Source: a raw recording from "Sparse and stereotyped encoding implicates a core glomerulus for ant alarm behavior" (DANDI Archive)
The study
The authors image odour-evoked calcium signals in the antennal lobe, the brain's first smell centre, of living clonal raider ants (Ooceraea biroi), and ask how alarm pheromones are represented across glomeruli and how alike this is between individuals.

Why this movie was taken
It is one of many recordings in which ants received an alarm pheromone, a general odorant or paraffin oil (negative control). Here a transgenic worker, 91-98 days into adulthood, received 3% 4-methyl-3-heptanone, an ant alarm pheromone, from 2.3 to 7.3 s. GCaMP6s is in olfactory sensory neurons, whose axons end in the glomeruli; it brightens as calcium rises. Right antennal lobe; up is lateral, right is anterior, though the picture may be rotated or mirrored. Left panel: fluorescence, dim planes brightened. Right panel: largest rise among planes over the first two volumes, black (0% or less) to white (+150%); falls are not shown. Movement or depth drift can also cause speckle, patches or bright edges there. Maximum projection of 8 of 33 planes (35-140 µm deep), so depths overlap; sideways shifts were corrected per plane. 40 volumes, about 1.2 s apart, 0-47.18 s; 0.385 µm per pixel.

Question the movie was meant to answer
Does calcium in the antennal lobe change around the odour pulse, and if so where, when and for how long?

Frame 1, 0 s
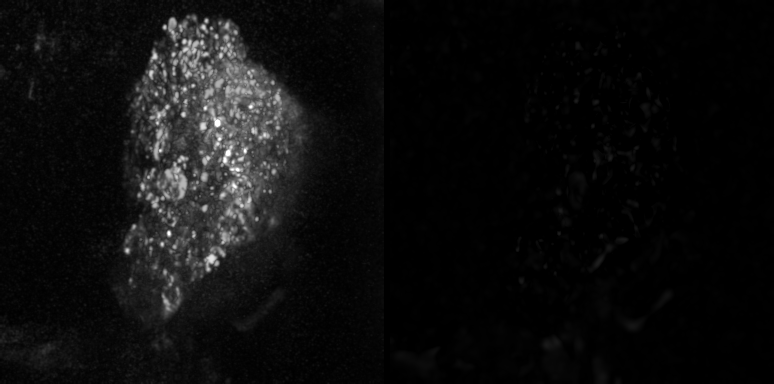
The ant's antennal lobe is at rest, about two seconds before the alarm pheromone arrives. Olfactory sensory neurons in the antenna send their axons here. In insects generally, neurons sharing an odorant receptor converge on the same glomerulus, where they synapse onto projection neurons and local interneurons. Clonal raider ants have about 500 glomeruli, so an odour can be encoded by which of them become active. When an odorant drives spikes, calcium enters the axon terminals and triggers transmitter release; GCaMP6s reports that sensory input, not the output of the lobe.

The sensory axons fill a well-defined lobe with resting GCaMP6s fluorescence, densely packed with small bright spots and a few larger rounded profiles, probably axon swellings and glomeruli overlapping in depth. The brightest spots need not be active, since reporter amount and axon density also set resting brightness. The rise map is almost black, with only faint scattered flecks and no glomerulus standing out, but this frame belongs to its own baseline, so near-zero change is partly built in.

The experiment asks whether 4-methyl-3-heptanone recruits few or many glomeruli, and how long their calcium stays raised. A real response should fill a glomerulus-sized patch and follow the pulse.

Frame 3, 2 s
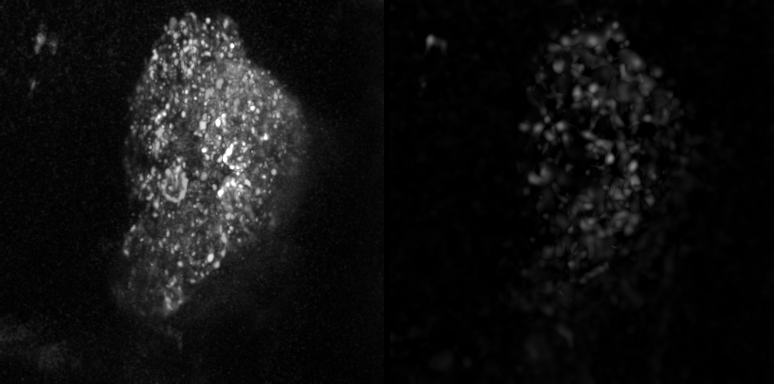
The lobe has probably shifted in depth just as the pheromone valve opens, so this is not yet clear evidence of a sensory response. The rise map goes from almost black to dozens of faint patches across nearly the whole lobe in one volume, yet the sensory axons are no brighter overall. Instead, their fine pattern changes: the large rounded profile now looks like a hollow ring with a crescent of apparent rise along its edge, and some bright spots toward the lateral tip fade or are replaced. A patch outside the lobe also rises, which odour-driven input to glomeruli would not explain. A new optical slice through the same terminals fits all of this.

The tissue was already moving before the odour: between 0 and 1 s the axon pattern also rearranges, and a thin curved tube outside the lobe shrinks to a short piece. A startle to the pulse is therefore not needed to explain the shift, although one could add to it. Early calcium entry could be hidden among the patches, since this volume starts about 0.1 s after onset and GCaMP6s rises over hundreds of milliseconds. It is also the first volume outside the baseline. Glomeruli that truly respond should keep brightening in place.

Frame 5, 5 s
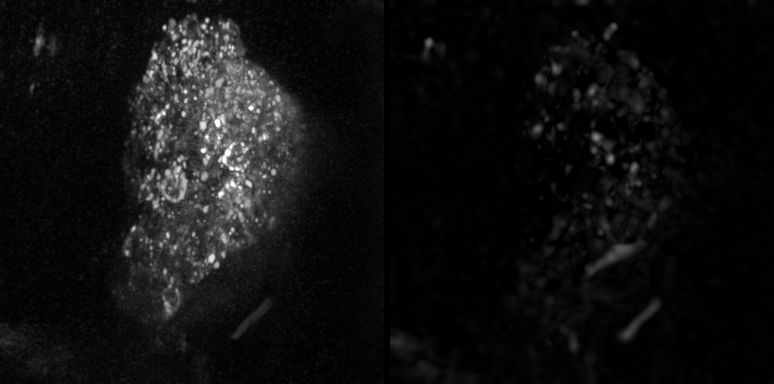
A small group of sensory axon terminals near the lobe's lateral-posterior edge probably begins to respond, about 2.5 s into the pheromone pulse. Over a patch roughly 10 µm across, close to glomerular size, their fluorescence steps up by about 13% in one volume, and the patch gains in the rise map while most others thin out. The axon pattern elsewhere now resembles the pre-odour volumes more closely than at any time since onset, so a new optical slice is an unlikely cause; calcium entering terminals as their neurons spike fits better. The lag would include odour travel and the reporter's rise time. One volume alone proves little, so the rise must hold.

Movement continues around it. A smooth rod, only a faint curved trace at 0 s and barely traceable one volume ago, sharpens outside the lobe on its medial side, and a second elongated streak appears along the medial-anterior edge. Neither has the shape of a glomerulus; they are probably non-neural, such as tracheal tubes with autofluorescent walls, carried into the imaged planes, perhaps by muscle or gut movement. The crescent on the large ring has gone. A few central spots persist in place without strengthening; they could be weakly active terminals or a steady depth offset.

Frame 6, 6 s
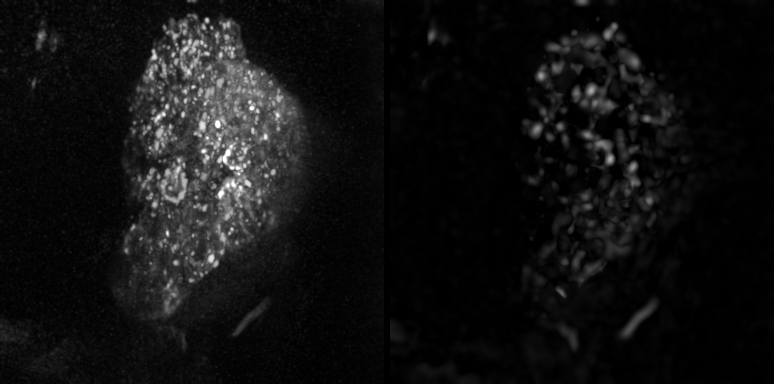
The lateral-posterior terminals hold their rise for a second volume, still within the pheromone pulse, while the lobe around them probably moves again in depth. They stay about 14% brighter than before the odour, in the same place, although the slice through neighbouring axons has changed; sustained calcium entry under a continuing odour would do this.

The renewed rise across the rest of the lobe cannot be read as broad sensory recruitment. Patches have spread and strengthened from the lateral tip to the medial part, but the axons' resting fluorescence has not brightened to match. The streak along the lobe's medial-anterior edge has vanished in one volume, the ring near the medial tip has lost its hollow outline, and a crescent of rise now curves around a dark centre mid-lobe. Terminals sliding through the imaged planes explain all three.

Several other spots stay in place and strengthen, in the centre and toward the lateral-anterior edge. Weak calcium entry into a few groups of axon terminals is possible there too. Many are only about 5 µm across, however, more like axon swellings than whole glomeruli, and the same depth shift could raise them. Decay after the odour ends at 7.3 s would favour calcium.

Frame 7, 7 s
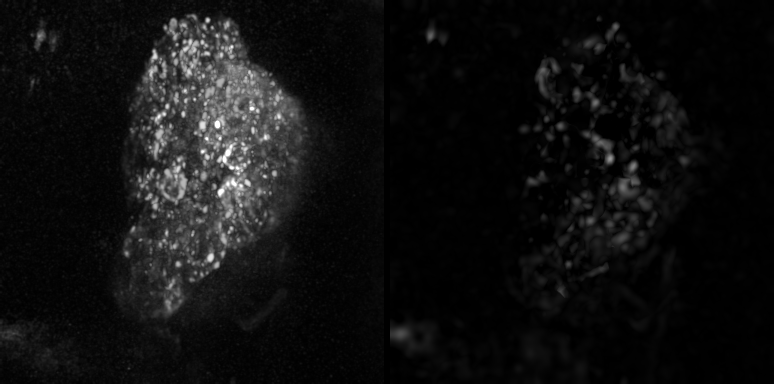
The lateral-posterior terminals stay active as the odour valve closes, while most other patches fade because the lobe has probably moved in depth once more. Thin nested arcs about 15 µm long now outline this group in the rise map. The changing slice probably shapes them, but the terminals remain about 15% brighter than before the odour, so raised calcium is the better explanation for the signal itself. Fading elsewhere is not yet odour-driven decay: the volume starts almost exactly at 7.3 s, GCaMP6s takes around a second or longer to dim, and the odour must also clear.

A second candidate appears. Medial and anterior to the mid-lobe crescent, a C-shaped patch about 10 µm across rises to about three times the lobe's average, just as its surroundings weaken. It is close to glomerular size and comes about 5 s after odour onset, later than the first group. The axon cluster beneath it brightens little, so a new slice could still contribute.

The rod outside the lobe dims and looks curved in the same interval, and tissue beyond the medial-posterior side appears to rise, as expected of movement. The mid-lobe crescent and a spot beside it stay in place, the crescent somewhat weaker.

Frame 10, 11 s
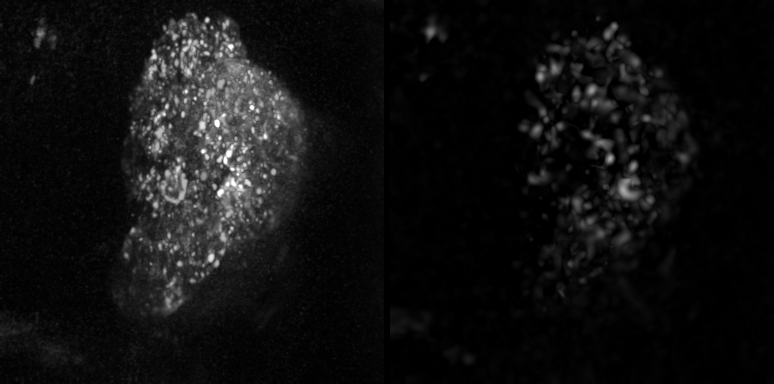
Two small groups of sensory axon terminals now carry a raised signal in the seconds after the valve closes, while the rest of the lobe changes mainly with movement. At 10 s the lobe is again close to its pre-odour depth and most patches shrink, yet the lateral-posterior terminals reach about 18% above rest, and the C-shaped patch, medial-anterior to the mid-lobe crescent, is the strongest in the lobe. By 11 s the first has slipped to about 14% and the C-shaped patch is still strengthening. Lingering odour or slow calcium clearance could sustain both. The hollow C could be terminals lining a glomerular rim, or partly a rim held at a new depth; it is less certain than the lateral-posterior group. Other ants in this dataset given 4-methyl-3-heptanone show pulse-following rises at corresponding lateral-posterior and medial-anterior sites, which supports both.

The rod outside the lobe sharpens and then almost disappears. The crescent weakens and recovers, the lateral-posterior arcs break into spots, and patches spread across the lobe again just as the rod goes, much as at 6 s. Any true response therefore looks sparse; in related recordings this odorant, at a higher concentration, activated a median of only two to four of about 500 glomeruli (PMC11265976).

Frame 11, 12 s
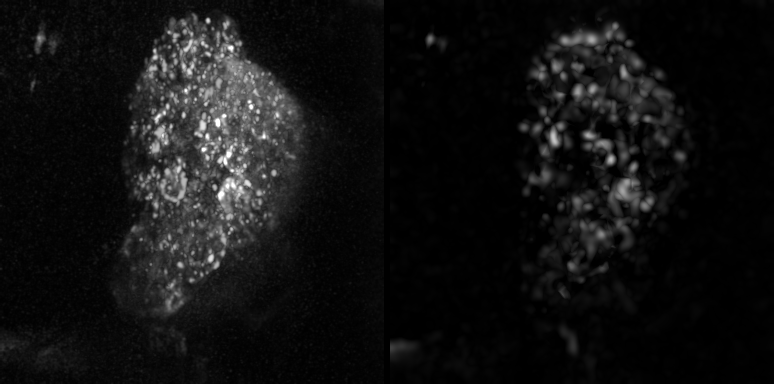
The lateral-posterior terminals begin to dim, about 5 s after the odour valve closed, from about 14% to 10% above rest. Calcium clearing as sensory drive falls would do this. The C-shaped patch has not followed: it stays in place, strengthens a little further and broadens into layered arcs, while the axon cluster beneath looks smeared without clearly brightening. Terminals filling with calcium should brighten as a unit, so part of this growth is probably a bright cluster displaced through the slices, on top of any real rise.

Tissue movement accounts for most other change. Apparent rises strengthen across the lateral half of the lobe, too late for fresh odour drive, and include a band hugging the lateral tip, as expected if the lobe's edge shifts. A streak of non-sensory tissue also appears just beyond the medial tip, where odour-driven terminals would not be expected. The mid-lobe crescent and its neighbouring spot persist; lingering odour could hold them up, but a lasting depth offset since baseline explains their steadiness equally well.

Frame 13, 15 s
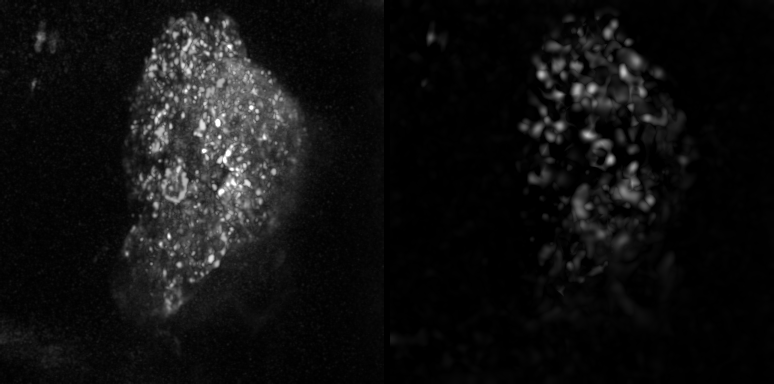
Both candidate groups of sensory terminals decline, roughly 6-7 s after the valve closed. The lateral-posterior terminals are down to about 6-7% above rest, less than half their peak, which fits calcium clearing. The C-shaped patch holds and curls more tightly at 13 s, then dims and breaks up by 15 s. Its timing also suits clearing calcium, but the bright axon cluster beneath it loses brightness as a dark gap opens along its edge, and decay alone would not rearrange an outline, so movement adds to the loss.

The tissue is clearly still shifting. In the same volume an elongated patch of similar length appears just posterior to the C-shaped one, too late for direct odour drive. The band at the lateral tip has largely gone by 13 s, and the non-sensory streak beyond the medial tip fades by 15 s. The mid-lobe crescent, its neighbouring spot and a pair of spots lateral to them barely change. Such steadiness fits a lasting depth offset better than a decaying response, although sustained calcium remains possible.

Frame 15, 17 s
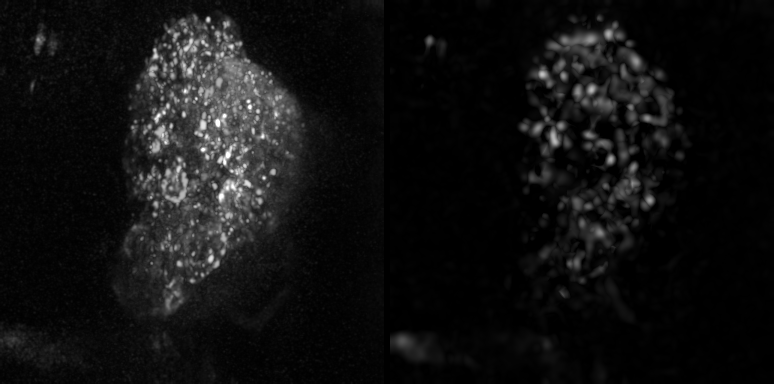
The C-shaped patch loses what set it apart from its surroundings, about 10 s after the odour valve closed, while movement keeps reshaping the rest of the lobe. At 13 s it rose almost three times as much as the lobe's average; by 17 s it is below twice, split into small spots in the same place. A remnant is still present at 16 s. Such a slow fall after the pulse suits calcium clearing from its terminals, though the changing outline shows re-slicing as well. The lateral-posterior terminals dim more slowly and remain about 6-9% above rest.

By 16 s the band at the lateral tip returns, the hooked patch on the anterior edge extends, and the rod outside the lobe comes back into view before fading by 17 s. Tissue beyond the medial-posterior side, well away from the terminals, also appears to rise, which fits another depth shift better than a late sensory response. The elongated patch posterior to the C-shaped one shrinks and fragments, and fine spots now cover this medial region, probably a new slice through axon swellings. The mid-lobe crescent and its neighbouring spot dim slightly and the lateral pair trade brightness; this coincides with movement, so it is weak evidence of calcium clearance.

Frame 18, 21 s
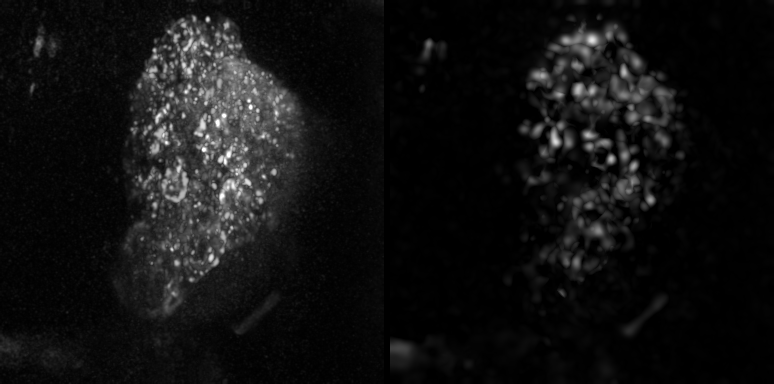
Tissue movement now looks rhythmic, while the lateral-posterior terminals keep a small residual rise of about 5-7%, 11-13 s after the odour valve closed. GCaMP6s itself should have cleared by now, so lingering odour, continued firing or a depth offset must hold it up.

The rod outside the lobe sharpens at 18 s, all but vanishes at 19 s and returns at 21 s. A faint patch on the lobe's posterior flank is fainter at 18 s than at 17 and 19 s. Tissue alternating between two depths could explain this; gut, muscle or haemolymph pumping could drive it, and sampling every 1.2 s may hide its true period.

Rises in the lateral half strengthen at the tip and on the lateral-anterior side as the axon pattern slips further from its resting form, so a slower depth drift probably underlies the rhythm. Where the C-shaped patch broke up, a rounded whorl about 10 µm across is visible by 18 s and lasts through 21 s, without new odour, but it no longer stands out from the many other rises. The mid-lobe crescent and its spot persist too, so their dimming at 17 s was not lasting calcium clearance. Repeated slicing through the same terminals is the simplest reading of these.

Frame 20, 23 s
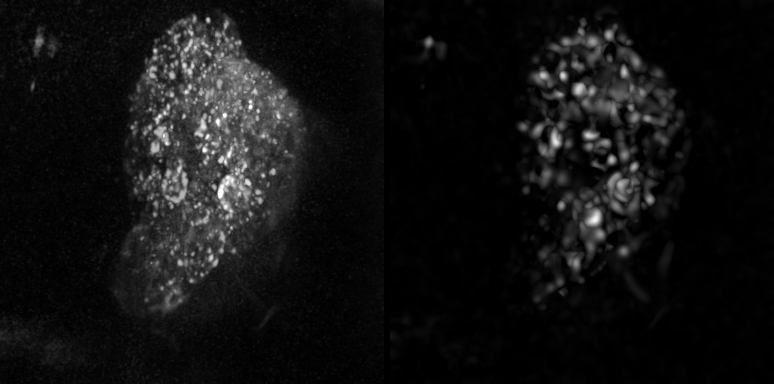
The sensory tissue probably slides to a depth not sampled before, rather than responding anew 14-16 s after the odour valve closed. At 23 s the lobe's axon pattern is further from its resting form than at any earlier time. The whorl where the C-shaped patch had been brightens at 22 s and opens by 23 s into concentric arcs about 15-20 µm across, while the axon cluster beneath resolves into a bright ring. Calcium entry would brighten these terminals without such a change of outline, so nested rims moving through the slices fit better.

Beside the lobe, the rod dims at 22 s and is only a short fragment by 23 s, as differently angled streaks, perhaps other tracheal branches, appear along the medial-anterior margin. This does not continue my simple two-depth alternation, so the rhythm is less secure.

A compact patch posterior-medial to the whorl flares abruptly at 23 s, more than threefold above the volume before. Filled and several micrometres across, it could reflect a brief burst of spontaneous sensory activity, but it appears together with the new slice, which leaves that unproven. The mid-lobe crescent and its spot persist.

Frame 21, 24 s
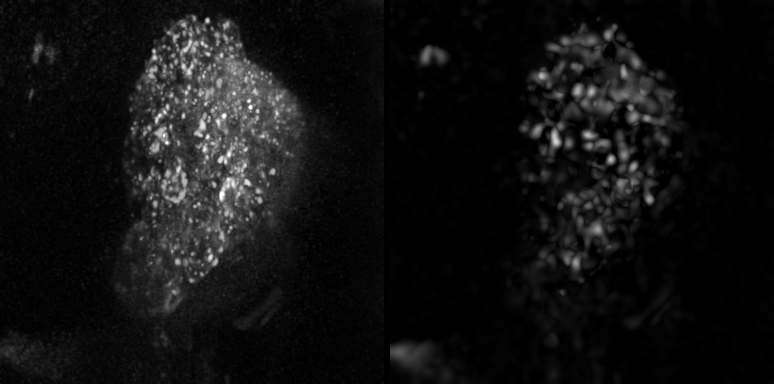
The lobe probably shifts in depth again across its whole extent. The compact patch posterior-medial to the whorl, which flared in the last volume, collapses within one volume to a dim, irregular remnant. GCaMP6s usually takes about a second or more to dim, and here the neighbouring whorl breaks into small spots and the bright ring in the axon cluster beneath it loses its outline at the same moment, so loss from the imaged planes explains the patch better than calcium clearance.

Outside the lobe, tissue beyond the medial-posterior side rises strongly, and the rod fragment is replaced by a broader, double-edged band, as expected if a tracheal tube now lies along the slices. The mid-lobe crescent, its neighbouring spot and the lateral pair hardly change in the rise map, yet the fine axon pattern reshuffles almost as much in the lateral half as in the medial half, so the movement is not confined to one side. It could come from gut, muscle or the oesophagus, but that is a guess. No new odour-locked response emerges; the lateral-posterior terminals keep only a small residual rise.

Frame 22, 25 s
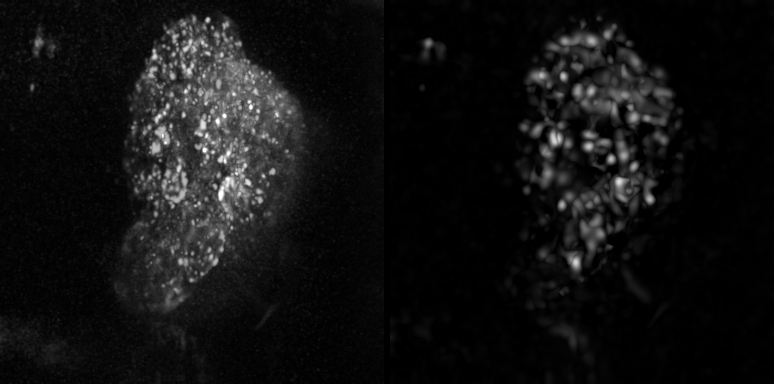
The medial side of the lobe probably swings partly back in depth about 18 s after the odour valve closed, so the returning patches are unlikely to be a new sensory response. Where the whorl had broken into small spots, a bright, hollow C-shaped patch re-forms within one volume, but the axon cluster beneath it rearranges rather than brightening as a whole. At the medial tip the small looped profile gives way to a smoother, rounded margin, as expected from a different slice through the tissue.

Outside the lobe, the strong rise beyond the medial-posterior side nearly vanishes and the double-edged band thins to a short streak, both reversing the last change.

The posterior sensory axons now change too: one bright spot splits lengthwise in two and patches appear medial to it, so the displacement is not confined to the medial half. The mid-lobe crescent, its neighbouring spot and the lateral pair persist, without the decay expected of odour-driven calcium.

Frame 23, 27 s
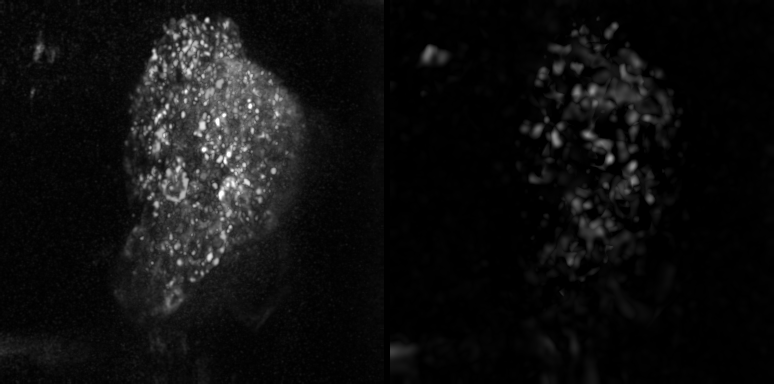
The lobe probably steps back toward its resting depth, and most apparent rises collapse within one volume, about 19 s after the odour valve closed. Its axon pattern suddenly resembles the pre-odour one more closely than in any volume of the last several seconds. On the medial side several features recall 24 s: the C-shaped patch breaks into small spots, the looped profile returns at the medial tip, and tissue beyond the medial-posterior side rises again. The rest of the lobe goes further, since rises are now much weaker than they were at 24 s.

The step reaches the lateral half too: the band at the lateral tip largely disappears and rises on the lateral-anterior side weaken. On the posterior side, the split spot becomes a single narrow one. Such abrupt, widespread loss without general dimming of the axons fits a slice nearer the baseline depth better than calcium clearing in many glomeruli together.

The mid-lobe crescent, its neighbouring spot and the lateral pair remain, but most are dimmer. Slow calcium clearance could contribute, yet their dimming coincides with the movement, so it is not evidence of a decaying odour response.

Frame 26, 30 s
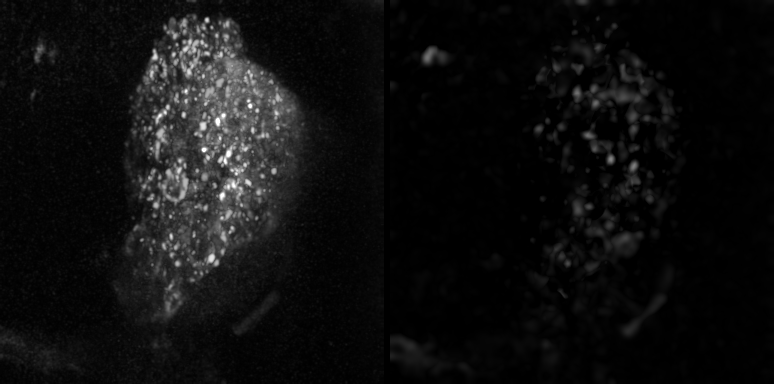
The lobe probably moves once more and then settles closer to its baseline depth, so the dimming by 30 s, about 23 s after the odour valve closed, is not clearly calcium clearance. At 28 s the band at the lateral tip and the lateral-anterior rises return; both fade by 29 s, and by 30 s most patches are weaker. The sensory axons do not dim overall to match.

One member of the lateral pair nearly disappears at 28 s, then both stand out at 29 s, and the mid-lobe crescent also loses and regains its shape. Odour-driven calcium clearing slowly would not reverse like this, so these landmarks too depend partly on depth.

Outside the lobe, the rod sharpens by 29 s and stays at 30 s while the streak beyond the medial tip fades. Rod in view with sparse patches recalls 5 s, suggesting a similar depth. A broad patch strengthens at the nearby medial-anterior margin, too late for direct odour drive.

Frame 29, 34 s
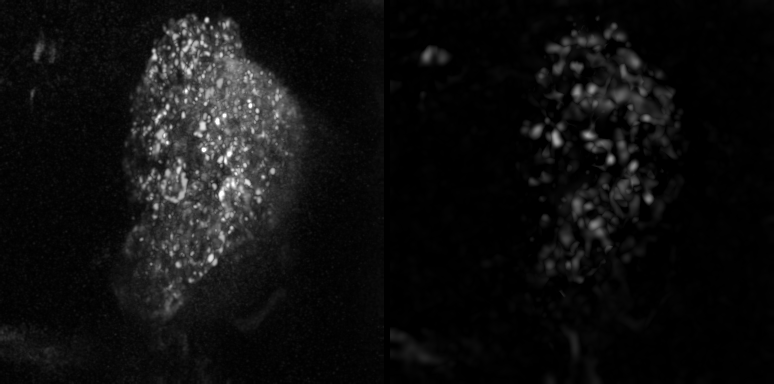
The lobe eases away from its resting depth again, gradually rather than in one jump: rises strengthen over each of the three volumes to 34 s, while its axon pattern changes less from volume to volume than it did earlier. At 31 and 34 s the non-sensory streak beyond the medial tip appears and a compact medial spot brightens, while at 33 s both fade and the broad patch at the medial-anterior margin returns. The rod vanishes at 31 s and returns only as a dim, bent piece. This suggests movement riding on a slower drift, perhaps gut or muscle pumping, though one volume per 1.2 s cannot give its period.

The lateral-posterior terminals that brightened with the odour have meanwhile sunk back to their pre-odour brightness by 34 s. The whole lobe has dimmed by about 5%, so a small excess may remain.

The lateral pair and two spots near the posterior edge strengthen through 34 s, and a diffuse lateral-anterior patch builds until 33 s. Growth over seconds could be spontaneous sensory activity, but it starts over 23 s after the valve closed, and the axons do not brighten overall. Slow depth drift is therefore likelier than an odour response.

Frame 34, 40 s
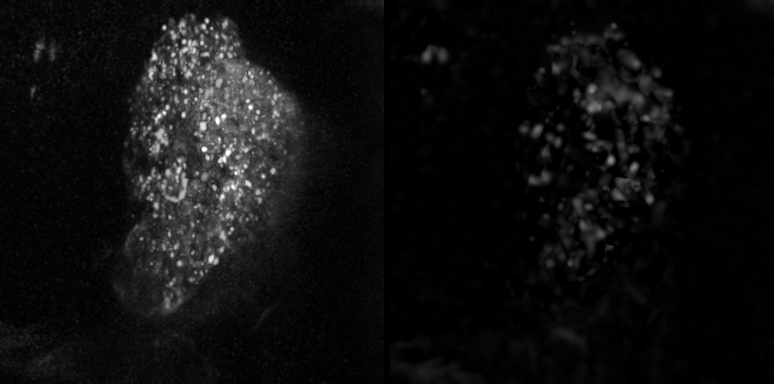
The lobe probably keeps shifting from volume to volume, in its lateral as well as its medial half, while drifting slowly back toward rest, so the weakening of most rises by 40 s, about 33 s after the odour valve closed, is too late and too uneven to be a pheromone response ending. The rod outside the lobe vanishes by 36 s, returns sharply at 39 s and shrinks to a thin fragment at 40 s. Tissue beyond the medial-posterior side also rises most at 39 s, as expected if both ride on one movement.

The spots near the posterior edge, whose steady growth I noted, flicker and end dimmer, so that growth was not sustained. The diffuse lateral-anterior patch persists but softens after 36 s. Where the C-shaped patch had been, a compact patch re-forms at 35 s, loosens at 38 s and partly recovers, yet the bright axon cluster there has separated into spots by 40 s. Calcium entry should brighten that cluster; re-slicing would rearrange it. Weak spontaneous sensory activity remains possible.

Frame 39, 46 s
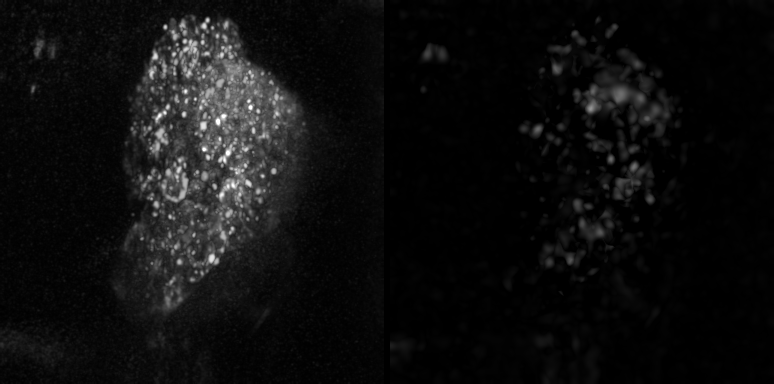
The lobe probably swings through another depth at 44 s and then largely returns, with no new response emerging by 46 s, nearly 39 s after the odour valve closed. At 44 s, the whorl where the C-shaped patch had been dissolves and the pair of spots near the posterior edge fades, while tissue beyond the medial-posterior side and a patch outside the lobe both rise. By 45-46 s the whorl and pair re-form and the outside tissue dims. Sensory axons regaining the same pattern this quickly fits re-slicing better than renewed calcium entry. The lateral-posterior terminals that brightened during the pulse stay close to their pre-odour brightness.

The return is incomplete: another posterior-edge patch stays faint, and the diffuse lateral-anterior patch ends stronger in its centre. That patch spans more than isolated axon swellings, so spontaneous sensory activity is possible, but it grows too late for direct odour drive, and slow depth drift could raise it. Other weak or sparse pheromone input may still be hidden by the movement.

